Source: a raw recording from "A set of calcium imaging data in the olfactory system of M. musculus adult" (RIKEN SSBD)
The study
In vivo two-photon GCaMP imaging of the adult mouse olfactory system, from sensory neurons to mitral/tufted cells, comparing activity during nasal airflow and during odors at several dilutions.

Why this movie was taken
It is one of many odor recordings, collected as a narrow strip scanned fast enough to follow single sniff cycles. The mouse is tracheotomized, with artificial sniffing at one cycle per 0.6 s (inferred). GCaMP3 (brighter when calcium rises) is in mitral/tufted cells, inferred to be dendrites in glomeruli. Odor: guaiacol 1:1000 (inferred from the file label), for 12 s. Stimulus times are not recorded; onset near 55 s is inferred from other sampled trials of the series. Both panels show the same 326 x 24 µm strip. Top: fluorescence. Bottom: dF/F against the mean of 48-53 s, blurred by 4 µm; black no change, red +30%, yellow +80%, white +150% or more, blue -25%, cyan -50%. Frames are 0.094 s apart, each the mean of 3 scans, covering 48.0-75.9 s of an 81 s recording. No motion or bleaching correction; no structure is labelled.

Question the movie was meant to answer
Does calcium signal in this strip change around the odor period, where and when, and does any change follow the sniff cycle?

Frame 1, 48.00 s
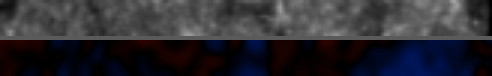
Mitral and tufted cells carry the olfactory bulb's output, and the GCaMP3 here probably fills their apical dendritic tufts inside glomeruli. From other work, each glomerulus collects axons of sensory neurons sharing one odorant receptor; their glutamate depolarises the tufts, and calcium enters through voltage-gated channels and NMDA receptors. Periglomerular and short-axon cells restrain this drive, so an odor can excite some glomeruli and suppress others. Some sensory neurons also respond to airflow pressure, so artificial sniffing alone can pace the bulb. Guaiacol will test whether odor adds to, suppresses or retimes that rhythm.

Now, about 7 s before the inferred onset, the dendrites are at rest with respect to odor. The neuropil is already moderately fluorescent, in broad mottled patches separated by darker gaps, which are probably two or more glomeruli and the spaces between them. Most of the strip lies close to its baseline mean, but one broad patch near an end, and a smaller spot nearer the middle, sit modestly below theirs. Because that baseline averages about eight sniffs, the broad dip could be a low-calcium phase of an airflow-driven cycle in that glomerulus. Slow spontaneous activity, slight tissue motion or noise could also explain it, and one frame cannot decide.

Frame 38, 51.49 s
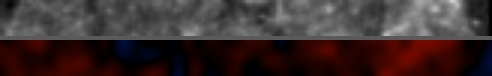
The mitral/tufted dendrites at both ends of the strip are already taking up calcium once per sniff, before any odor is expected. In the brighter end glomerulus the GCaMP3 signal swings from about 6-12% below baseline to 6-11% above it, with highs near 48.35, 49.03, 49.62, 50.82 and 51.44 s, about 0.6 s apart; only the pulse near 50.24 s barely forms. The glomerulus at the opposite end follows the same beat, with similar highs and without a gap. This regularity matches the inferred artificial sniffing and speaks against slow spontaneous bursting or noise.

The tissue between the ends pulses far less, by only a few percent, and the borders are sharp, so tissue movement is a poor explanation. Airflow is the probable drive: in other work roughly half of glomeruli receive airflow-sensitive receptor axons, to differing degrees (PMC13116878), and receptor neurons lock to the breathing rhythm without odor (PMC7378796). The end glomeruli probably belong to more pressure-sensitive receptors. The failed pulse near 50.24 s, missing on one side only, suggests that local inhibition or variable drive can still gate a glomerulus from sniff to sniff.

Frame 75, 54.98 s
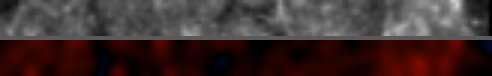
The end glomeruli keep pulsing with airflow, and the size of each pulse varies more than its timing. In the brighter end glomerulus the tufts' GCaMP3 signal peaks near 52.05, 52.64, 53.20, 53.81 and 54.45 s, at about 14-15% above baseline for the first two and 5-10% afterwards, and is peaking again at 54.98 s. Between peaks it falls to 2-8% below. The opposite end glomerulus pulses at the same moments, at a steadier 6-9%. The 0.6 s interval holds throughout, as expected if each artificial sniff delivers one pressure stimulus to airflow-sensitive receptor neurons.

The glomerulus-sized region next to the brighter end joins only weakly, by about 3%, and the middle tissue by about 2%, so mechanosensitive input is probably unequal between glomeruli. Sister mitral and tufted cells, in other work coupled by gap junctions and by shared glutamate, would rise together within a glomerulus. Changing periglomerular inhibition could scale the pulses from one sniff to the next. GCaMP3 is fast enough to follow them: its half-decay after a short spike train is about 0.19 s in cortical slices (PMC3465963).

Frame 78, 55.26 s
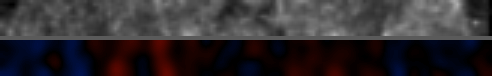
The glomeruli at both ends of the strip are in the low-calcium part of their airflow cycle, right around the inferred odor onset. GCaMP3 signal in their mitral/tufted dendrites goes from about 7-10% above baseline at 54.98-55.07 s to 1-3% below it at 55.26 s. This fall comes on schedule, about 0.6 s after the previous one, so it needs no special cause such as early odor-evoked suppression. The weakly pulsing tissue between them stays near or slightly above baseline.

Receptor input driven by nasal pressure has probably waned for this sniff, while pumps clear calcium and periglomerular inhibition, known from other work, helps end dendritic firing. The two glomeruli fall together because they probably share the same airflow stimulus, not because they are wired to each other. No excitatory odor response is visible yet. If the rhythm continues, the next airflow rise should begin within about a tenth of a second, and an odor carried by that inhalation would reach the receptors at this same point of the cycle.

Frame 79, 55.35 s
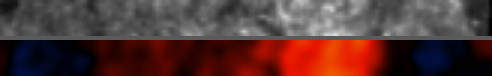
Mitral/tufted dendrites in a single glomerulus, lying just inward of the brighter end glomerulus, have abruptly taken up calcium: this is the first odor response. Within one 0.094 s frame their GCaMP3 signal jumps from near baseline to about 35% above it, several times any pulse this glomerulus made with airflow alone. The rise fills a patch about 65-70 µm across, a plausible glomerular width, and stops sharply at the end-glomerulus side.

Such a fast, patch-wide onset suggests synchronous glutamate release from receptor axons, probably amplified by external tufted cells and spread among sister dendrites. It begins just as the next airflow rise is due, so guaiacol's first effective inhalation is the best explanation. In three other trials of this field the onset falls at the same point of the airflow cycle although its clock time differs by up to 0.3 s, which makes a chance spontaneous burst unlikely.

The end glomeruli are still 2-3% low, in their airflow trough, which began before this rise; inhibition from this glomerulus is not needed to explain it. Tissue toward the middle rises only weakly, to about 8-13%.

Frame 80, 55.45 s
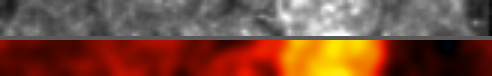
The mitral/tufted dendrites of the activated glomerulus are still gaining calcium, so their drive is outlasting the first 0.1 s. Their GCaMP3 signal roughly doubles, from about 35% to 65% above baseline on average, within the same borders. Receptor axons are probably still releasing glutamate, with external tufted cells amplifying it. GCaMP3 also lags calcium, so part of this climb may report spikes already fired.

Weaker odor activity now appears in the middle tissue, which reaches roughly 10-25%, well above its 2% airflow pulses. That region extends more than 60 µm from the active glomerulus, so scattered light is a poor explanation for all of it; weaker odor input in the same inhalation is more likely.

The two end glomeruli both rise from just below baseline to about 4%. That is no more than the upstroke of their usual airflow pulse, so neither shows a clear odor response yet, and the two still move together. Their receptors may respond poorly to guaiacol or more slowly, or periglomerular and short-axon cells may be holding them down.

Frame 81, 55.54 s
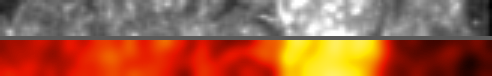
Calcium entry is spreading to mitral/tufted dendrites across the far half of the strip, turning a nearly single-glomerulus response into a broad, graded one. In the middle tissue the GCaMP3 signal rises in one frame from about 17% to 35% above baseline, and in the far end glomerulus from 4% to 25%, which now clearly exceeds its airflow pulses of under 10%. The first-activated glomerulus slows its climb, reaching about 85%. The weaker regions therefore trail by about 0.1 s. Their receptors may bind guaiacol less well and recruit their axons only as odor builds up within the inhalation. Weak lateral excitation between glomeruli is less likely to act so evenly.

The adjacent end glomerulus reaches about 14%, no more than its larger airflow pulses before odor. It may so far be following pressure alone, with odor drive absent, late or limited by inhibition. Because every region rises with this inhalation, airflow probably contributes a small shared part, but it cannot supply the large responses. Tissue texture stays in place, so movement is a poor explanation.

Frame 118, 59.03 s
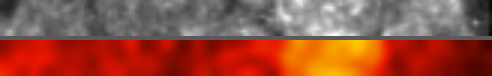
The mitral/tufted dendrites of the first-activated glomerulus fire one large calcium pulse per sniff, and the pulses shrink while the odor is presumably still on. Their GCaMP3 signal peaks at about 87% above baseline at 55.6 s, 103% at 56.1 s, then 87%, 78%, 73% and 73% by 58.6 s, while the troughs sink from about 63% to 37%. The 0.6 s beat is the airflow rhythm seen before odor, so each inhalation probably triggers a fresh release of glutamate. The high troughs mean that calcium or receptor drive does not clear between sniffs.

The decline probably combines receptor-neuron adaptation, for which there is evidence in other work (PMC4585128), with presynaptic and periglomerular inhibition. The middle tissue and far end glomerulus also pulse, peaking at 44-51% until 58.1 s and somewhat lower afterwards.

The adjacent end glomerulus stays near its airflow size in the first sniff, about 20%, then jumps to 37% in the second at 56.35 s and climbs slowly to 47% by 58.7 s. Its odor recruitment is thus delayed by a whole sniff, as if drive had to build up or early inhibition had to relax.

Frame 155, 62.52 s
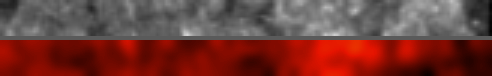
The mitral/tufted dendrites of the first-activated glomerulus keep pulsing with every sniff, and their response is now declining only slowly. GCaMP3 peaks come at about 68% above baseline at 59.15 s, then 66%, 64%, 62%, 63% and 60% by 62.14 s, 0.6 s apart; the troughs settle from about 36% to 26-32%. Most of the loss happened in the first few sniffs of odor, so fast adaptation has largely run its course and receptor release per inhalation is now nearly steady.

The far end glomerulus and middle tissue pulse on the same beat, their peaks sinking from about 35-40% to 26-29%. They lose proportionally more, which would suit weaker receptor input that adapts further or stronger local inhibition.

The adjacent end glomerulus peaks at 37-45% near 59.3 and 59.9 s, then at only 23-28% by 61.7-62.3 s. Its peaks fall about 0.15 s after those of its strong neighbour, although before odor the two rose together. Guaiacol has therefore changed its timing, and perhaps delayed receptor input or inhibition from the active glomerulus is setting the new phase.

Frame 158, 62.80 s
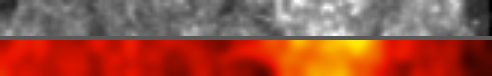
The mitral/tufted dendrites of the first-activated glomerulus take up another pulse of calcium, the thirteenth since onset. Their GCaMP3 signal climbs from about 26% above baseline to 43% by 62.61 s and 57% by 62.80 s, slowing at the end. The rise starts twelve 0.6 s cycles after the first one, so a new inhalation probably triggers another synchronous glutamate release from receptor axons.

The order of the sniff is clear. The strong glomerulus rises first; the middle tissue and far end glomerulus climb from about 14-15% only after 62.61 s, to 24-27%; the adjacent end glomerulus stays at 14% until the last frame, then reaches 24%. Such delays suit differing receptor sensitivity, airflow timing or local inhibition, and argue against a focus shift. The step of about 31 points is a little over a third of the first, large jump. Receptor adaptation, with some presynaptic or periglomerular inhibition, probably limits how much each inhalation can now add, and part of the calcium from earlier sniffs is still present when the new pulse begins.

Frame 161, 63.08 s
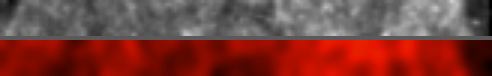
The mitral/tufted dendrites of the first-activated glomerulus lose this calcium pulse almost as quickly as they gained it. GCaMP3 signal drops from about 57% above baseline through 45% and 33% to 26%, the level before the pulse, so one rise and fall takes about 0.56 s, close to one sniff. Sensory glutamate release has probably waned with the inhalation, while periglomerular inhibition helps stop dendritic firing and pumps clear calcium. The speed of the fall suits GCaMP3, whose half-decay is about 0.2 s after short spike trains in other neurons (PMC3465963). The remaining 26% may be incomplete clearance or drive that persists between inhalations.

The other glomeruli run later in the same cycle. The middle tissue and far end glomerulus hold near 25-28% at 62.89 s, then sink to about 15-17%. The adjacent end glomerulus peaks last, at about 27% near 62.9 s, and is still at 23% when its neighbour has emptied. Focus drift would not readily stagger three regions this way; later or longer input, or a different balance of local inhibition, would.

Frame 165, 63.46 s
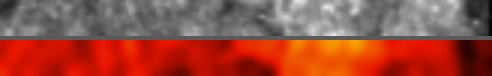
The mitral/tufted dendrites of the first-activated glomerulus fire the next pulse of their sniff-paced train. GCaMP3 signal climbs from about 26% above baseline to 38% at 63.18 s and 55% at 63.36 s, then begins to fall. The peak follows the last by about 0.6 s and at nearly the same height, so there is little further adaptation between the two cycles. Each inhalation probably renews receptor-axon glutamate release. External tufted cells, which can burst rhythmically in other work, may amplify it, but the beat is the one airflow set in the end glomeruli before odor, so they are unlikely to be the pacemaker.

The far end glomerulus stays near 14% until 63.27 s, then reaches about 27%; the middle tissue begins a little earlier and reaches 26%. The adjacent end glomerulus sags slightly to about 19% while its neighbour rises, then recovers to about 26%. Its activity is a delayed cycle and not steady drive. Late input or lateral inhibition could set that delay.

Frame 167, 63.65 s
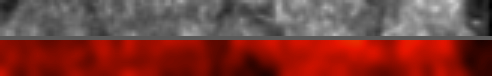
The mitral/tufted dendrites of the first-activated glomerulus are clearing this pulse in the second half of the sniff cycle. Their GCaMP3 signal falls from about 47% above baseline to 36%, then 25%, reaching the previous trough's level about 0.57 s after it. Receptor glutamate release has probably ebbed, and pumps and periglomerular inhibition do the rest. The repeated floor near 25% suggests a balance in which each inhalation adds about as much calcium as is cleared before the next.

The far end glomerulus falls from about 27% to 17% and the middle tissue from 26% to 18%, with their steepest loss in the last frame, trailing the strong glomerulus as before. The adjacent end glomerulus instead holds at 26-27% until 63.55 s and then eases only to 23%, because its own cycle runs later. A focus shift would not readily darken one glomerulus while its neighbour stays up. Delayed receptor input or local inhibition, set by the odor, would.

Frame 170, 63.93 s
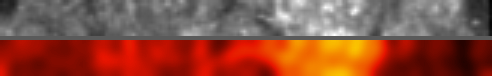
The mitral/tufted dendrites of the first-activated glomerulus fire again on the beat. Their GCaMP3 signal rises from about 25% above baseline to 29% at 63.74 s, 48% at 63.84 s and 56% at 63.93 s, slowing at the end. The last three pulses start about 0.6 s apart and reach 55-57%, so receptor axons probably release similar amounts of glutamate in each inhalation, with little added adaptation.

The adjacent end glomerulus is at the bottom of its own cycle: it falls from 23% to 13% in the frame in which its neighbour starts to rise, and stays at 12-13%. The drop repeats its previous sag more deeply. Waning airflow and odor input to its receptors would produce it, and inhibition recruited by the neighbour could deepen it; the movie does not report inhibition directly.

The far end glomerulus waits at about 12% through 63.84 s and only then reaches 17%, whereas the middle tissue climbs from 15% to 24%. The strip thus fills in sequence with each inhalation, strong glomerulus first, then middle, then the two ends.

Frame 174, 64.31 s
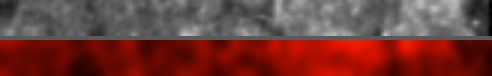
The mitral/tufted dendrites of the first-activated glomerulus clear their pulse, while the other regions peak later in the same sniff. GCaMP3 signal there falls from about 56% to 38% at 64.12 s and 24% by 64.31 s, returning to the previous floor, so the leftover signal is not building up.

The middle tissue and far end glomerulus peak near 64.0-64.1 s, at about 24%, then sink to 13-14%. The adjacent end glomerulus recovers to 23% at 64.12 s and slips only slightly; its peak trails its neighbour's by just under 0.2 s. Before odor these two glomeruli pulsed together with airflow. Measured against that earlier beat, the strong glomerulus now peaks about 0.1 s early and the adjacent one about 0.07 s late, while the far end has hardly moved. The same shifts recur in three other trials of this field. Guaiacol therefore changes not only how much each glomerulus fires but when in the sniff. Strong receptor drive would bring its threshold forward; weaker input, or lateral inhibition from the early neighbour, would push the other back. Phase could carry odor information to the cortex.

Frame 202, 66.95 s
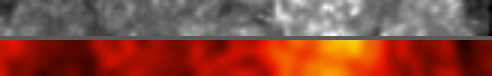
The mitral/tufted dendrites of the first-activated glomerulus pulse once in every sniff up to the inferred end of guaiacol, near 67 s. Their GCaMP3 peaks come at 64.54, 65.15, 65.75, 66.35 and 66.95 s, all at about 51-53% above baseline, with troughs at 21-23%. Neither the interval nor the height now changes, so receptor adaptation and inhibition have reached a steady level at about half of the largest pulse of this response. The constant beat, equal to the airflow rhythm before odor, makes inhalation-timed glutamate release much likelier than bursting paced inside the bulb.

The adjacent end glomerulus keeps its lag: it peaks at 23-27% near 64.7, 65.75 and 66.6 s, though some of its pulses are weak or merge, as if its receptor input and local inhibition nearly cancel. The far end glomerulus stays regular, with peaks near 20-23% and troughs of 7-9%. The middle tissue is weakest, mostly between about 10% and 20%. Odor drive therefore persists everywhere, with very different strength, through the last expected sniffs.

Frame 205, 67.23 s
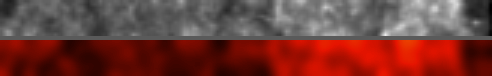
The mitral/tufted dendrites of the first-activated glomerulus clear another calcium pulse while those of the adjacent end glomerulus take calcium up, so the lag between these neighbours persists near the inferred end of guaiacol. GCaMP3 signal in the first falls from about 51% above baseline to 45%, 34% and 25% at 67.23 s, probably as inhaled glutamate drive wanes and pumps remove calcium. The end glomerulus climbs from about 19% to 27% over the same frames. Slower or weaker receptor input fits; release from lateral inhibition could add to it. Opposite changes in neighbours make focus drift a poor explanation.

The far end glomerulus peaks in between, at about 20% near 67.05 s, then falls to 11%, so it again trails the strong glomerulus by about 0.1 s. The middle tissue drops from about 20% to 11%.

This fall resembles earlier between-sniff declines, so it does not show odor offset. The next pulse, expected near 67.55 s, is the test: without odor, only the small airflow drive should remain.

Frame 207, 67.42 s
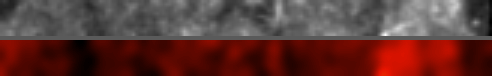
The mitral/tufted dendrites of the first-activated glomerulus have cleared most of their calcium, and the next pulse has not appeared: this is the first hint that guaiacol drive is ending. Their GCaMP3 signal drops from about 25% above baseline to 17% at 67.32 s, then 11%, well below the 21-26% floor of earlier cycles. On the 0.6 s rhythm a steep rise should have started by now. Probably the latest inhalation brought little odor, so receptor axons released less glutamate while pumps kept removing calcium. The lower floor suggests that the leftover signal between sniffs depended on repeated odor drive. A late or weak pulse remains possible for another frame or two.

The adjacent end glomerulus stays at 22-25%, easing only slightly, which fits its later cycle and makes focus drift a poor explanation for its neighbour's loss. The far end glomerulus rests near 8-9%, the usual trough of its cycle. Odor loss would not yet show there, because its airflow pulse is not due for another 0.2 s or so.

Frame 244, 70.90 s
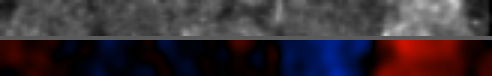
The mitral/tufted dendrites of the first-activated glomerulus have lost their odor pulses and dropped below baseline, confirming the offset. Their GCaMP3 signal falls from about 11% above baseline to zero at 67.9 s, then stays about 5-8% low (11% at the centre), with barely a 1% ripple where airflow alone gave about 3% before odor. Three other trials do the same, so drift or bleaching is an unlikely cause. Receptor adaptation or lingering inhibition of resting activity would fit.

The airflow rhythm itself continues. The adjacent end glomerulus pulses every 0.6 s, with peaks of 41%, 42% and 47% at 67.7, 68.3 and 68.8 s, then 39%, 31% and 28%, and the far end pulses at about 22% falling to 13%. The adjacent glomerulus is thus more active than in the last five seconds of odor, when it averaged 20%. This offset rise also recurs across trials, so release from inhibition by its silenced neighbour, or a rebound, is likelier than a spontaneous swell.

A thin process at the border of the silent glomerulus rises to about 25% by 68.6 s and fades by 71 s. It may be a dendrite of a more active cell. The middle tissue settles near baseline.

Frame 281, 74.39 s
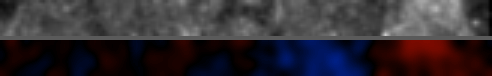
The mitral/tufted dendrites of the first-activated glomerulus stay in a prolonged low-calcium state, while airflow keeps pacing the glomeruli at both ends. GCaMP3 signal in the first holds about 6-9% below baseline from 70.90 to 74.39 s without clear recovery. The middle tissue stays within a few percent of zero, so uniform bleaching is a poor explanation. More probably, adapted receptor axons release less resting glutamate, or periglomerular inhibition persists; potassium currents left by the spiking usually fade sooner.

The adjacent end glomerulus still pulses every 0.6 s, with peaks of 23-26% at 71.3, 71.9, 72.5 and 73.1 s, 23% at 73.7 s and only 10% at 74.3 s. Its troughs sink from about 11% to 3%. It is returning to the small airflow pulses of the pre-odor state, so its extra drive after odor lasted several seconds and is now fading. The far end glomerulus pulses at the same moments with peaks falling from about 12% to 4%; its troughs now lie about 5-7% below baseline, much as before odor. Both ends therefore keep sensing airflow, whereas the glomerulus that responded most to guaiacol does not visibly do so.

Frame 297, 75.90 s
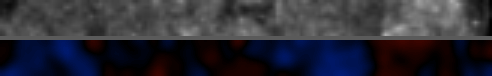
The mitral/tufted dendrites of the odor-activated glomerulus stay quiet through further sniffs. Their GCaMP3 signal remains about 4-8% below baseline, with a ripple of only about 1% per sniff since the odor pulses stopped, against about 3% before odor. Airflow drives these tufts weakly at best, so their large pulses depended on guaiacol, and even the small airflow component is now reduced. Adapted receptor neurons, which in other work account for glomerular habituation after a long odor (PMC4585128), would lower both resting glutamate and the response to pressure. Lasting inhibition could do the same, and the movie cannot separate the two.

The end glomeruli still follow the sniff. The adjacent one peaks at about 8% near 74.9 s and 18% near 75.5 s, with troughs near zero; the far end peaks at the same times at 6% and 1%, from troughs of about 7% below baseline. These are the 0.6 s airflow pulses seen before odor, so both have returned close to their starting state, while pulse size still varies from sniff to sniff. Movement is a poor explanation, because the tissue between them does not pulse.

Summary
Mitral and tufted cells receive sensory glutamate on dendritic tufts inside glomeruli, where periglomerular cells restrain them; GCaMP3 reports the resulting calcium. Before odor (48-55 s), the glomeruli at both ends of the strip pulsed together every 0.60 s, by about 7% either side of baseline, while the tissue between them pulsed only 2-3%: probably airflow sensed by pressure-sensitive receptor neurons. At 55.35 s, near guaiacol's inferred onset and just as an airflow rise was due, the glomerulus next to the brighter end took up calcium, reaching 87% in the first sniff and 103% in the second. The middle and far end followed about 0.1 s later and more weakly; the adjacent end glomerulus responded clearly only in the second sniff. The strong glomerulus then pulsed with every sniff, its peaks falling to about 57% by 62.8 s and levelling off at 51%, as receptor adaptation and inhibition probably settled. Its next pulse failed at 67.4 s. It then stayed about 5-9% below baseline to 75.9 s, while the end glomeruli kept pulsing with airflow.

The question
Calcium clearly changes around the inferred odor period: strongly in one glomerulus from 55.35 to about 67.4 s, weakly in the middle and far end, and one sniff late in the adjacent end glomerulus, which rises again after odor. The activity follows the sniff cycle before, during and after odor. The rhythm keeps a period of 0.601 s throughout, and the strong glomerulus fires 20 consecutive pulses on it (for example 62.76, 63.34 and 63.94 s). In three other trials of this field the odor response also starts at the same point of the airflow cycle, which argues against an intrinsic tufted-cell pacemaker. An airflow-only rhythm is present in the end glomeruli and nearly absent between them. Without recorded sniffs or valve times, the phase relative to inhalation and the exact odor timing remain unsettled.

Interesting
First, guaiacol changed sniff timing. Glomeruli that pulsed together with airflow separated: the strong one moved about 0.1 s earlier, its neighbour about 0.07 s later, and the far end hardly moved. All four trials agree, so I am confident in the shift. Receptor strength or lateral inhibition could set it; imaging receptor axons and blocking local GABA receptors would tell them apart, and other odors would show whether phase carries odor identity.

Second, the strong glomerulus fell below its pre-odor level for at least 8 s, and its small airflow ripple shrank to about a third. The deficit recurs in all four trials, so drift is unlikely. Receptor adaptation or lasting inhibition could reduce its readiness for the next odor; a second odor pulse and direct stimulation of the receptor axons would separate these.

Third, the adjacent end glomerulus became more active after odor ended, averaging about 34% at 68-70 s against 20% late in odor, and then faded over several seconds. Its repetition across trials makes a link to odor offset likely. Release from inhibition by its neighbour or a rebound is my guess; silencing short-axon cells would test it.

